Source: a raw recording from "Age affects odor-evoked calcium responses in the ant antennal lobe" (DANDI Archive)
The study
The authors image odour-evoked calcium signals in the antennal lobe of living clonal raider ants (Ooceraea biroi), comparing ants about two weeks old (nurse-like) with ants about two months old (forager-like). Stimuli are five general odorants and two alarm pheromones, at 3% or 48% in paraffin oil, or the solvent.

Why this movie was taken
It is one of many recordings made to compare odour coding across ages, not chosen for what it shows. A 60-day-old worker gets 48% 3-hexanone, a general odorant, triggered from 2.4 to 7.4 s. GCaMP6s in Orco-positive olfactory sensory neurons reports calcium in their axons in the glomeruli. Right antennal lobe; up is lateral, right is anterior, though the picture may be rotated or mirrored. Top row: mean of 4 planes 25-70 µm deep; bottom: 4 planes 85-130 µm deep. Left: fluorescence, contrast set per row; right: dF/F against the first 3 volumes (dark grey none, brighter a rise, black a fall). 40 volumes, 1.21 s apart, 0 to 47.18 s; 0.385 µm pixels. Only 8 of 33 planes are used, so some glomeruli are missed. Planes are aligned in x and y only; depth shifts can cause flicker or mottling, and bleaching slow dimming.

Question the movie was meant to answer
Does calcium in the sensory axons change around the 3-hexanone stimulus in this older ant, and if so where, when and in which direction?

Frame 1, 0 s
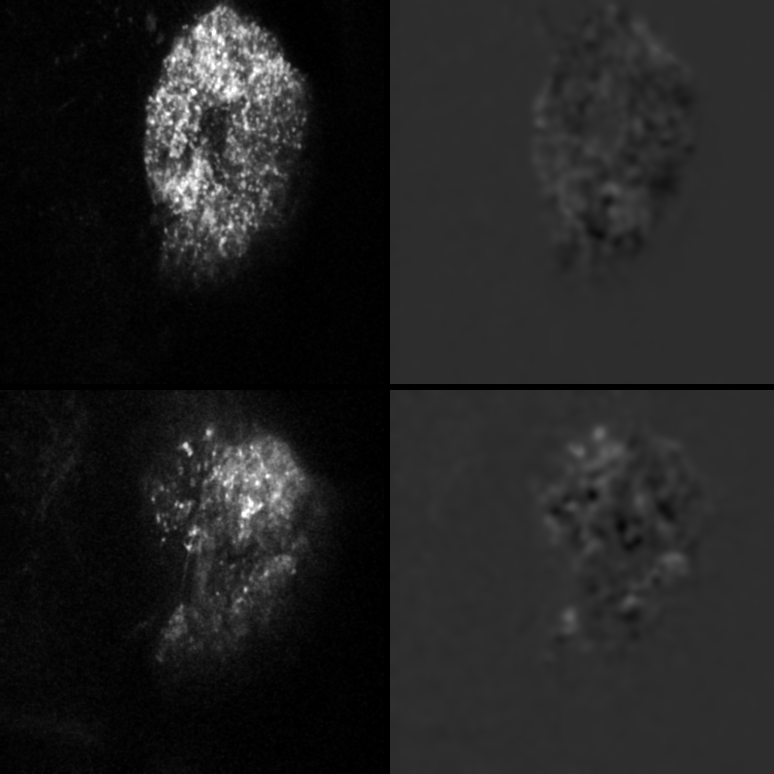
The sensory axons are at rest, because the odour is not triggered until 2.4 s. Orco-positive olfactory sensory neurons have their cell bodies in the antenna and send axons to the antennal lobe. In ants, neurons sharing a receptor generally converge on the same glomerulus, and a clonal raider ant has roughly 500 glomeruli. When an odorant opens the receptor-Orco channels, spikes travel to the terminals, calcium enters, and GCaMP6s brightens. Local interneurons and projection neurons, unlabelled here, then process that input.

Resting GCaMP6s already outlines the axons: in the shallower planes, fine puncta, probably terminals and varicosities, pack an oval lobe around a dimmer core, which probably holds few sensory endings. Deeper, the labelled axons are patchier, with a dense cluster, scattered bright puncta and faint strands that may be axon bundles.

The dF/F is a mottle of small rises and falls, strongest deep, with no convincing glomerulus-sized response. As this volume belongs to the baseline, the mottle probably reflects slight depth shifts and noise, though spontaneous firing could contribute. The experiment now tests whether 3-hexanone recruits many glomeruli or a few, and whether axonal calcium rises or falls in this forager-age worker.

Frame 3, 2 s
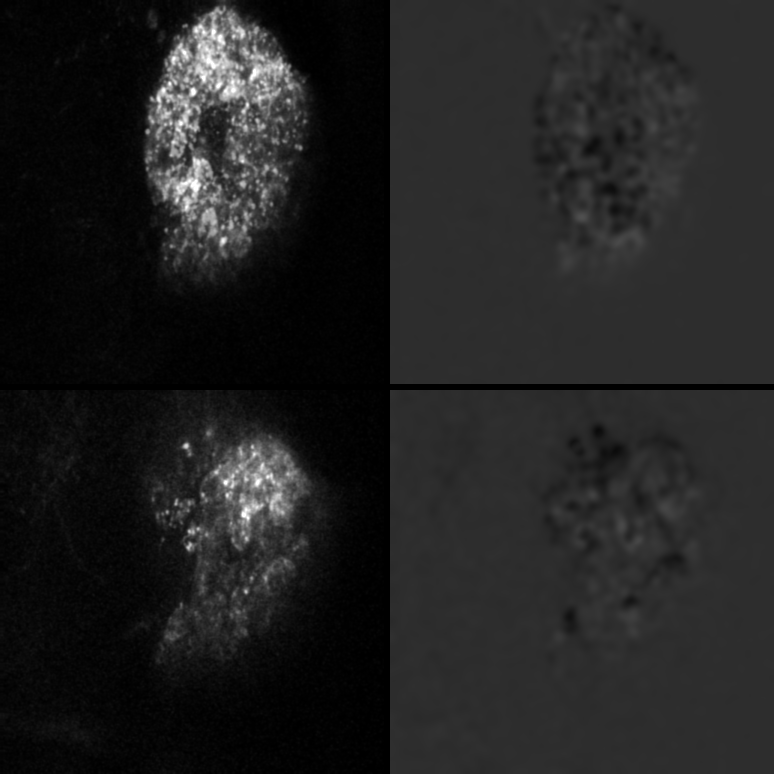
The sensory axons still show no odour response. This volume, at about 2.4 s, coincides with the trigger, and the odorant must still reach the antenna, open receptor-Orco channels and send spikes to the terminals.

The deep puncta along the lateral edge, above baseline at 0 s, are now below it, and so is a small patch at the opposite end of the lobe. Part of this reversal is arithmetic, because these three volumes are themselves the baseline and their changes must average to zero. Those puncta also dim in the fluorescence while neighbouring texture changes, so the tissue has probably shifted slightly in depth, which supports the earlier reading of the mottle. Changing spontaneous firing or early bleaching could contribute, but spread-out rises and falls fit movement better.

This sets the noise level: a real response should fill a glomerulus, exceed this flicker and persist across volumes.

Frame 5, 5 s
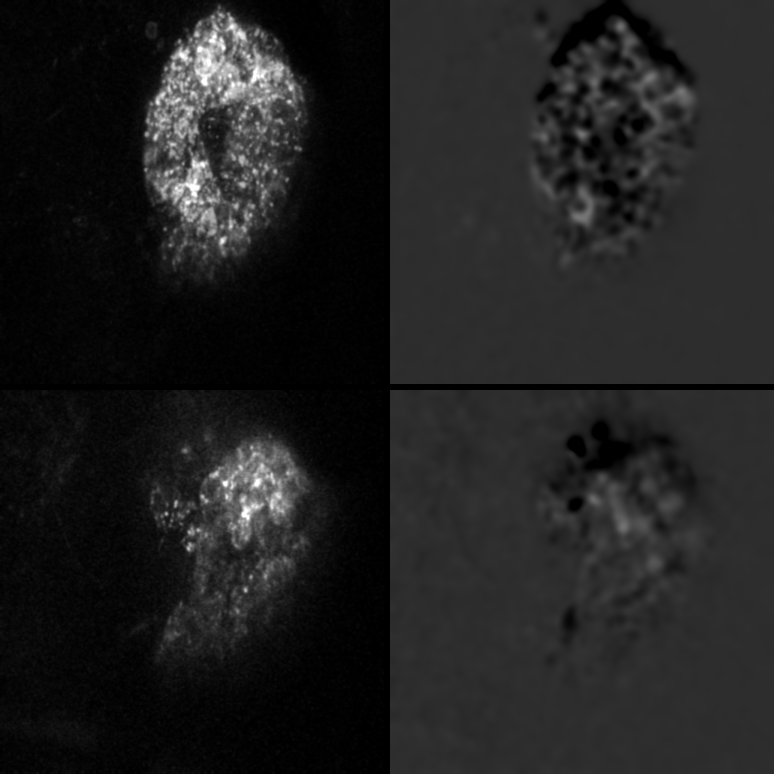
The sensory axons show at most the first trace of an odour response, although the odour valve has been open for about 2.4 s; odour still has to travel from valve to antenna. The dominant event is movement of the lobe. By 4 s the lateral half of the shallow lobe slides about 1 µm medially while its medial half moves far less, and the lateral margin of the shallow planes and the lateral puncta of the deep planes fall together and stay low at 5 s. Fine rises and falls fill the lobe, more than this sliding explains, so the tissue has probably deformed and shifted in depth as well. Loss along a continuous tissue edge fits displaced axons better than inhibition of particular receptor types. The ant may have moved in response to the odour or airflow, but the timing could be coincidence.

Two kinds of rise merit following. In the medial part of the shallow lobe, a partial ring around a dim core brightens by 4 s and persists; it could be terminals in a glomerulus's outer shell, but it arrives with the movement. In the deep cluster, an elongated central patch and small neighbours first rise at 5 s, by about 10 to 20%, after the movement has settled. They are modest, so calcium entry remains only a possibility.

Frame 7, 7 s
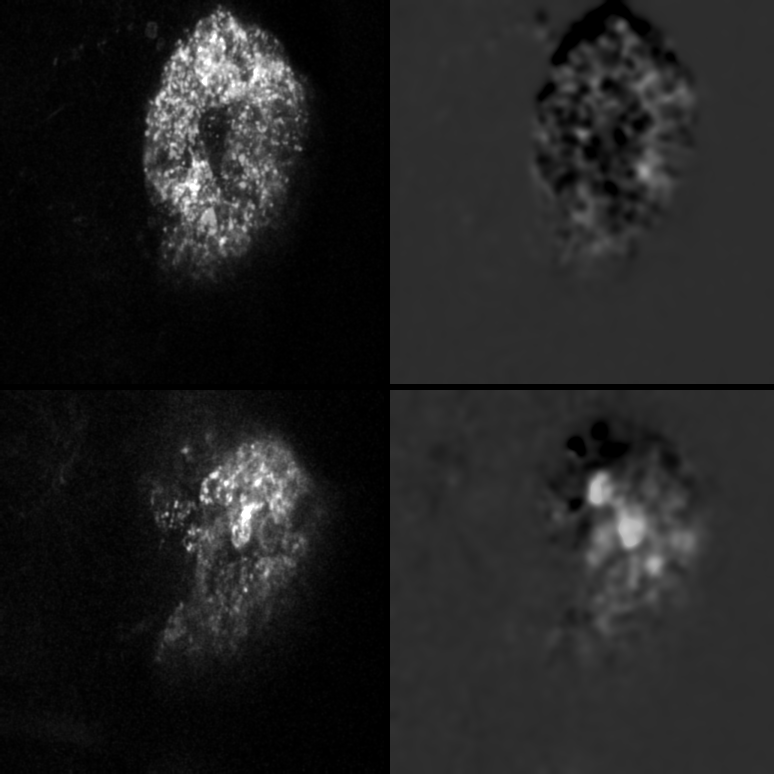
A subset of sensory axons is now responding: calcium is rising in their deep terminals while the odour valve is still open. Three compact patches in the deep cluster brighten at 6 s and strengthen by 7 s: one central, one nearer the lateral-posterior edge, and a smaller one anterior-medial to the centre. Each is about 75 to 80% above baseline by 7 s. The central patch also brightens in the fluorescence. At 6 s its walls are brighter than its middle; it looks filled at 7 s partly because the display compresses strong rises, so this does not show that calcium started in the outer terminals. Weaker rises surround the patches, and one begins on the anterior side of the shallow lobe.

Local, growing signals while the lateral losses barely change fit spike-driven calcium entry better than further movement. Each patch is probably one glomerulus or a few neighbours whose receptors detect 3-hexanone. The small rises at 5 s lie in these same fields and were probably the onset, so odour delivery probably explains much of the delay after the valve opened. The shallow partial ring has faded, weakening its case as a response.

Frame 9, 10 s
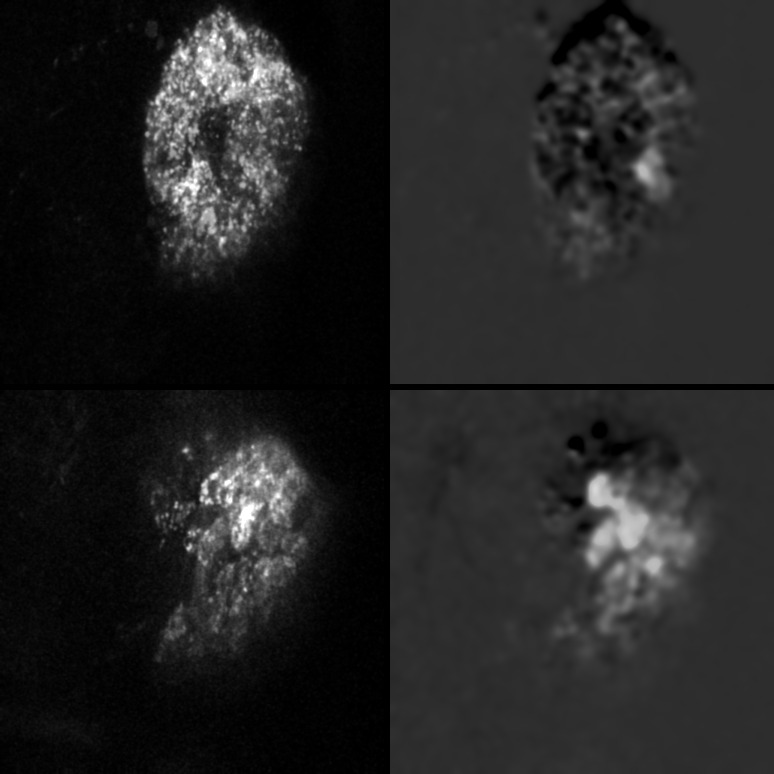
The responding sensory axons reach their strongest calcium signal about 1 to 2 s after the valve closes, and more of them have joined. Next to the central deep patch, on its posterior-medial side, a two-part patch that was faint at 7 s is strong by 8 s. The central and posterior-medial fields then level off, while the lateral-posterior and anterior-medial fields and a bridge between the two original patches still gain by 10 s. The bridge may be a glomerulus lying between them, though averaging four planes could merge neighbours. The weak rise on the anterior side of the shallow lobe is now a compact patch about 55% above baseline, so the response is probably not confined to deep glomeruli.

This growth fits the late onset: if odour takes about 2 s to reach the antenna, it would also clear late, and GCaMP6s is slow. Later-joining glomeruli may house less sensitive receptors, recruited by the high 48% dose. The weak rises spreading medially could be similar, or scattered light. The lateral losses persist largely unchanged, so new movement is an unlikely cause, and most of the shallow lobe remains unrecruited.

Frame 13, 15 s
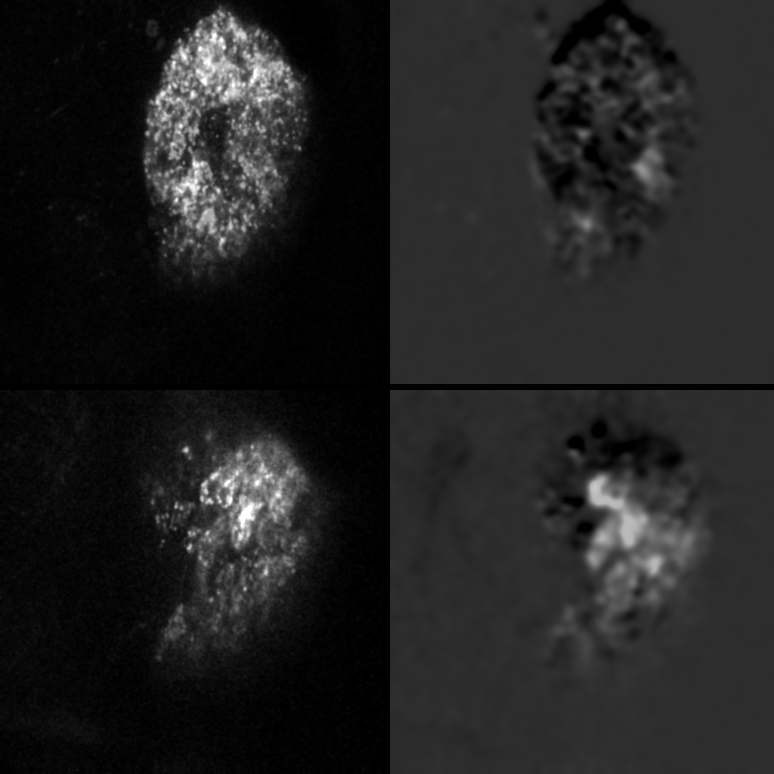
The sensory axons have passed their peak, and calcium is slowly falling in the same terminals that responded, though every deep field is still 50 to 90% above baseline over 7 s after the valve closed. The two-part posterior-medial patch declines steadily and the anterior-medial field least. The central and anterior shallow patches stay near their peaks until 13 s and drop only in the last volume, too abruptly to call recovery. In fly sensory axons most calcium rises fall rapidly after odour ends (PMC5960692), and GCaMP6s alone usually decays within a few seconds, so some receptors are probably still being driven, perhaps by odour lingering around the antenna after the 48% dose, or calcium is cleared slowly.

As it shrinks, the lateral-posterior patch becomes an arc around a dim core, continuous with the bridge I took for a separate glomerulus. Both may belong to one glomerulus's outer shell of terminals; in hornets, sensory axons enter glomeruli through such an outer rim (PMC5469875).

The deep lateral losses widen slightly, so drift or bleaching may add to the decline. A small medial shallow rise from 13 s is too weak to call recruitment.

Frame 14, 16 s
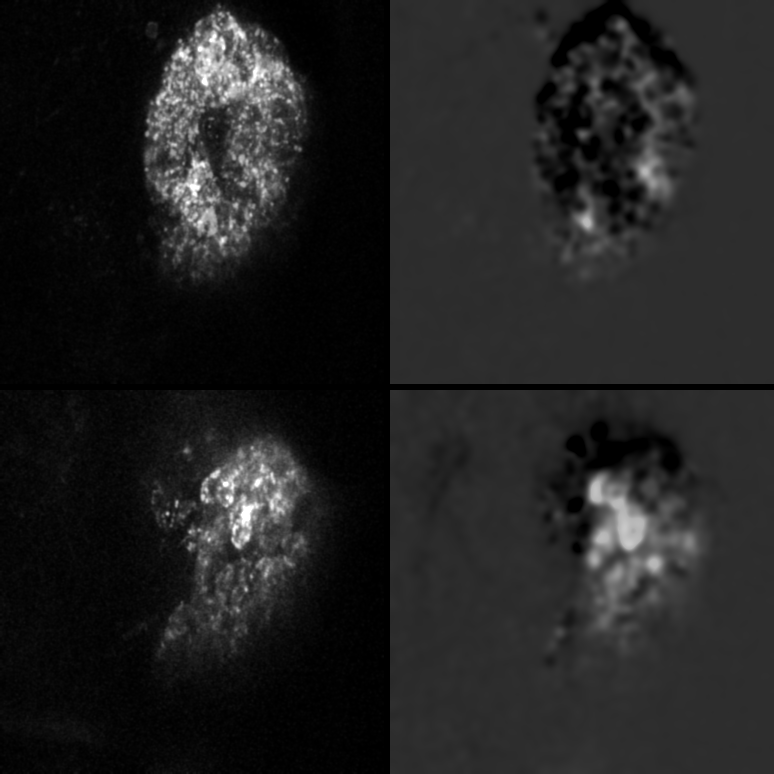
The responding axons still hold raised calcium over 8 s after the valve closed, but most of what changed in this single volume is probably the brain shifting in depth. Losses deepen abruptly along the lateral margin of the deep planes and as scattered spots through the shallow lobe, and a bright lateral punctum leaves the fluorescence, while the lobe's sideways position hardly changes. Simultaneous inhibition of so many unrelated axons is unlikely.

The new focal level shows the responding terminals differently. The central deep patch becomes a broad, sharply bounded oval, and the lateral-posterior one more clearly surrounds a dim core in both fluorescence and dF/F, which supports the outer-shell reading. The central and anterior shallow terminals regain what they lost at 15 s, which is more likely a changed cross-section than a second calcium rise, and makes that dip mostly displacement too. The medial shallow spot sharpens as well, but during this movement that cannot count as recruitment.

The lateral-posterior and anterior-medial fields do not rebound in this way, so the decline cannot all be the same focal shift.

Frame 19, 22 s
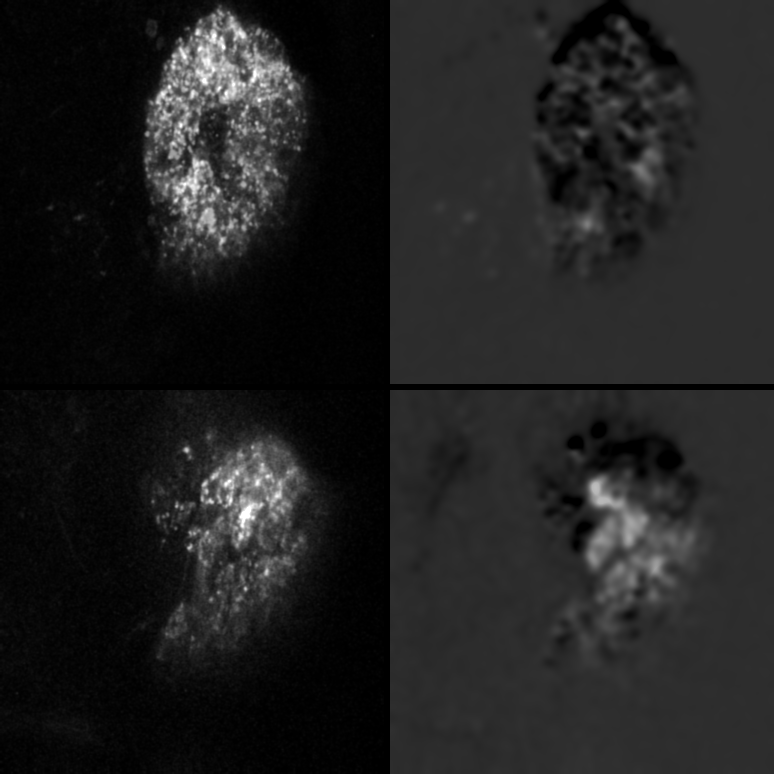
The sensory axons' calcium is falling, and the decline now stands out from the brain's movement. The tissue appears to move back and forth in depth: the broad central oval and the spotty shallow losses of 16 s shrink by 18 s, return at 19 s and shrink again by 22 s. The 16 s shift was therefore not a one-way step. A body or pumping movement sampled about once a second could cause this, but two cycles cannot establish a rhythm.

At matching tissue positions, the central deep terminals are slightly weaker at 19 s than at 16 s, and clearly weaker at 22 s than at 18 s. The lateral-posterior arc holds better and is now the strongest signal, closely followed by the anterior-medial field. This suggests unequal, glomerulus-specific recovery, perhaps because some receptors stay driven longer. The medial shallow spot follows the movement, so it is probably not recruitment. Lateral losses persist at both positions, because the shallow lobe's lateral half stays displaced about 1 µm medially throughout; the deep anterior-lateral loss also keeps deepening slowly. Over 14 s after valve closure, deep calcium has still not returned to baseline.

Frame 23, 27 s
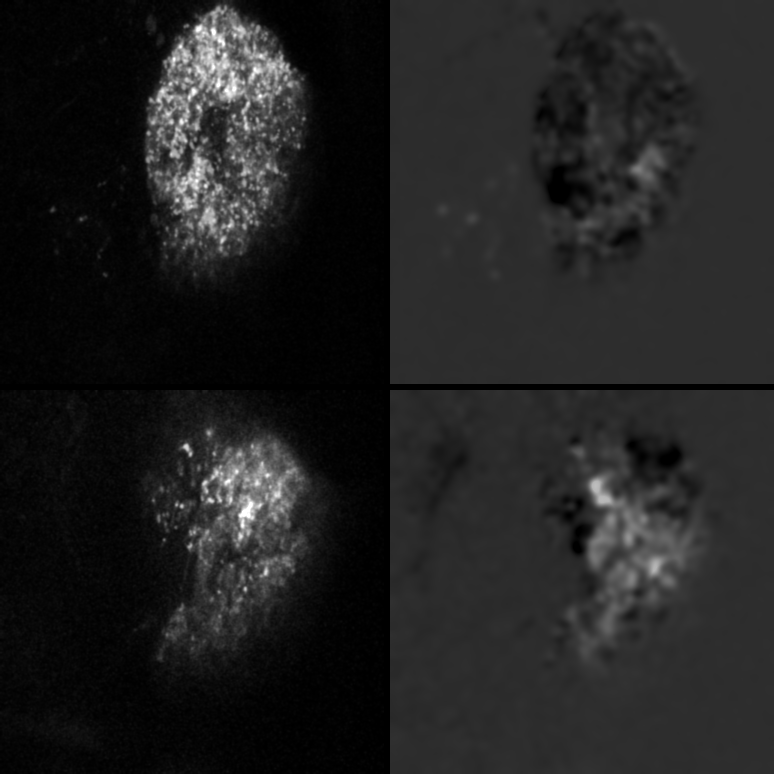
The responding sensory axons are moving toward rest, but raised calcium remains almost 20 s after the valve closed. The central deep terminals swell again at 24 s, then break into weak, fine texture by 27 s, while the lateral-posterior patch stays strong but shrinks to a small core. The anterior-medial field also stays about 70% above baseline, so it is one of the most persistent responses. Receptor drive or calcium clearance probably differs between glomeruli, but the central drop coincides with movement and may be partly a new cross-section.

The brain returns toward its baseline position. By 25 s the lateral half of the shallow lobe has slid back laterally, its margin recovers, and deep lateral puncta reappear in the fluorescence. This recovery argues against bleaching or inhibition as the main cause of those losses. The deep anterior-lateral loss does not recover, so it has a different cause or reflects lasting deformation. The anterior shallow patch survives the return, weaker, supporting a real response, while the medial shallow spot almost disappears.

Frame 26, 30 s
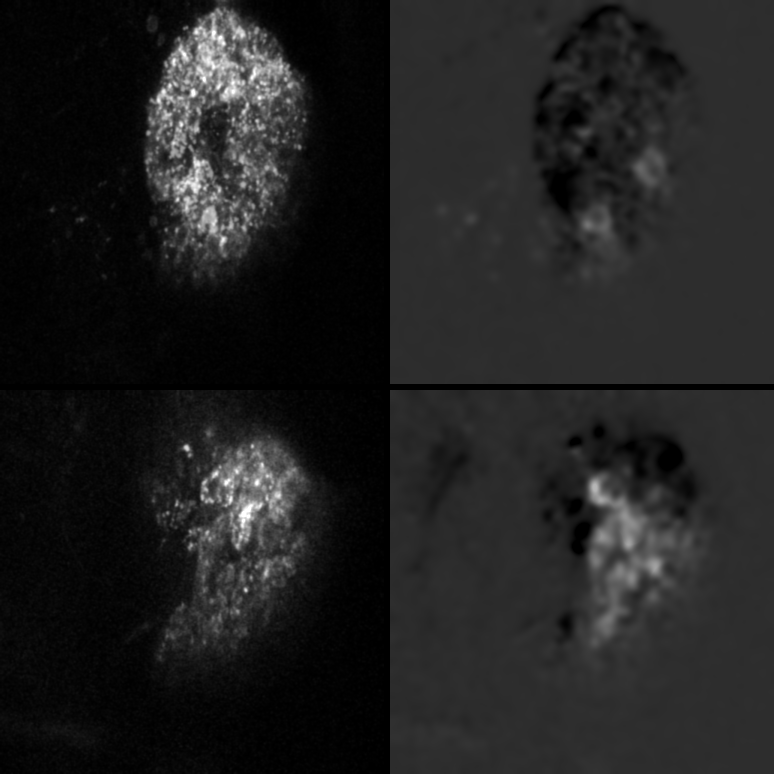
The responding sensory axons still hold residual calcium more than 22 s after the valve closed, but the brain has shifted again and changed which terminals are sampled. Little moves by 28 s; then at 29 s losses spread over the deep lateral margin and its puncta, the medial shallow spot returns, and both stay through 30 s. The recovery toward baseline position at 27 s was therefore only temporary.

The lateral-posterior patch reopens at once into an arc around a dim core and its average signal drops, while the central terminals rebound from about 26% to 45% above baseline. Opposite steps in a single volume are displacement, so part of the unequal decline seen by 27 s came from cross-section. Compared with 24 s, when the tissue lay in a similar position, the central field has nevertheless lost about a quarter of its signal and the lateral-posterior and anterior-medial fields less, so real and somewhat unequal decline remains. The anterior shallow patch persists at both depths and is now ring-like, as expected if terminals fill a glomerulus's outer shell. No new recruitment is convincing.

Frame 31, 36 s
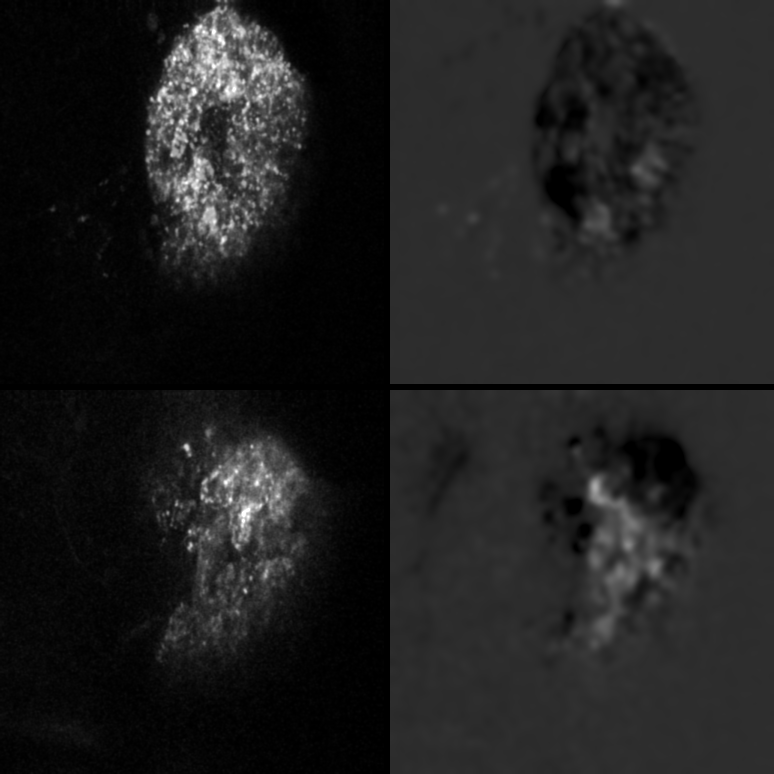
The responding axons still carry a slowly fading calcium residue almost 29 s after the valve closed, while the brain's continuing movement dominates this interval. The arc around the dim core and the anterior shallow patch both persist. The central and anterior-medial deep terminals, still 40 to 60% above baseline until 33 s, soften to 30 to 40% by 36 s. This is compatible with clearance, though the sharpest central drop, at 35 s, comes with movement.

Losses strengthen across the shallow lobe through 33 to 34 s as the medial shallow spot swells and signal appears just beyond its lateral tip; by 35 s most of these changes ease. Yet the deep anterior-lateral loss has grown into a broad area, and a posterior shallow loss also enlarges. These regions do not change together, so the brain is probably tilting or deforming, rather than simply moving up and down as I suggested at 22 s. The large deep loss has deepened gradually since about 12 s and hardly follows the back-and-forth shifts. It could resemble inhibition, but so slow a course, unrelated to the odour pulse, makes axons drifting out of the sampled planes, with some bleaching, more likely.

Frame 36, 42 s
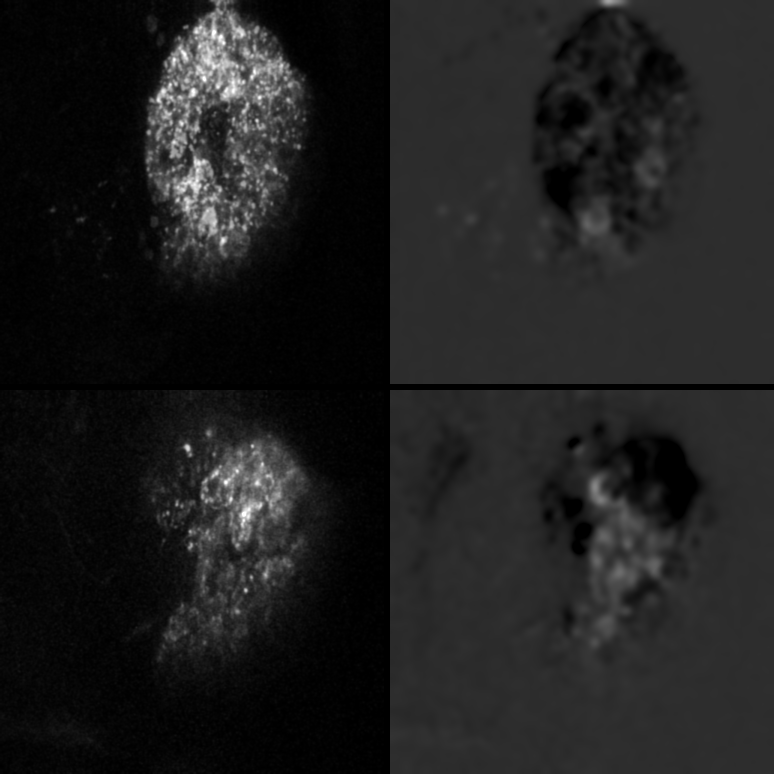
The responding axons keep only a weak calcium residue about 35 s after the valve closed, and most of this interval is the brain shifting back and forth again. At 39 s the medial shallow spot nearly vanishes, the posterior deep losses ease and the lateral-posterior arc narrows to a short streak; by 41 to 42 s all three reverse. Terminals that reappear with the focal level have not been newly activated. The arc survives each excursion, and it and the anterior-medial field keep nearly 30% above baseline, while the central and posterior-medial fields fall to under 20% and become diffuse. This ordering is the best evidence so far for slower recovery in some glomeruli.

At 42 s the medial shallow spot is a ring, probably a glomerulus's outer shell passing through focus, which may also explain the partial ring at 5 s. The anterior shallow patch fades at 39 s and returns as a faint ring, so at this stage it depends on depth too. The deep anterior-lateral loss barely eases at 39 s and ends wider, about 40% below baseline where it is deepest, far more than the roughly 10% dimming of the whole lobe. Bleaching alone is therefore a poor explanation; lasting deformation fits better, though inhibition cannot be excluded.

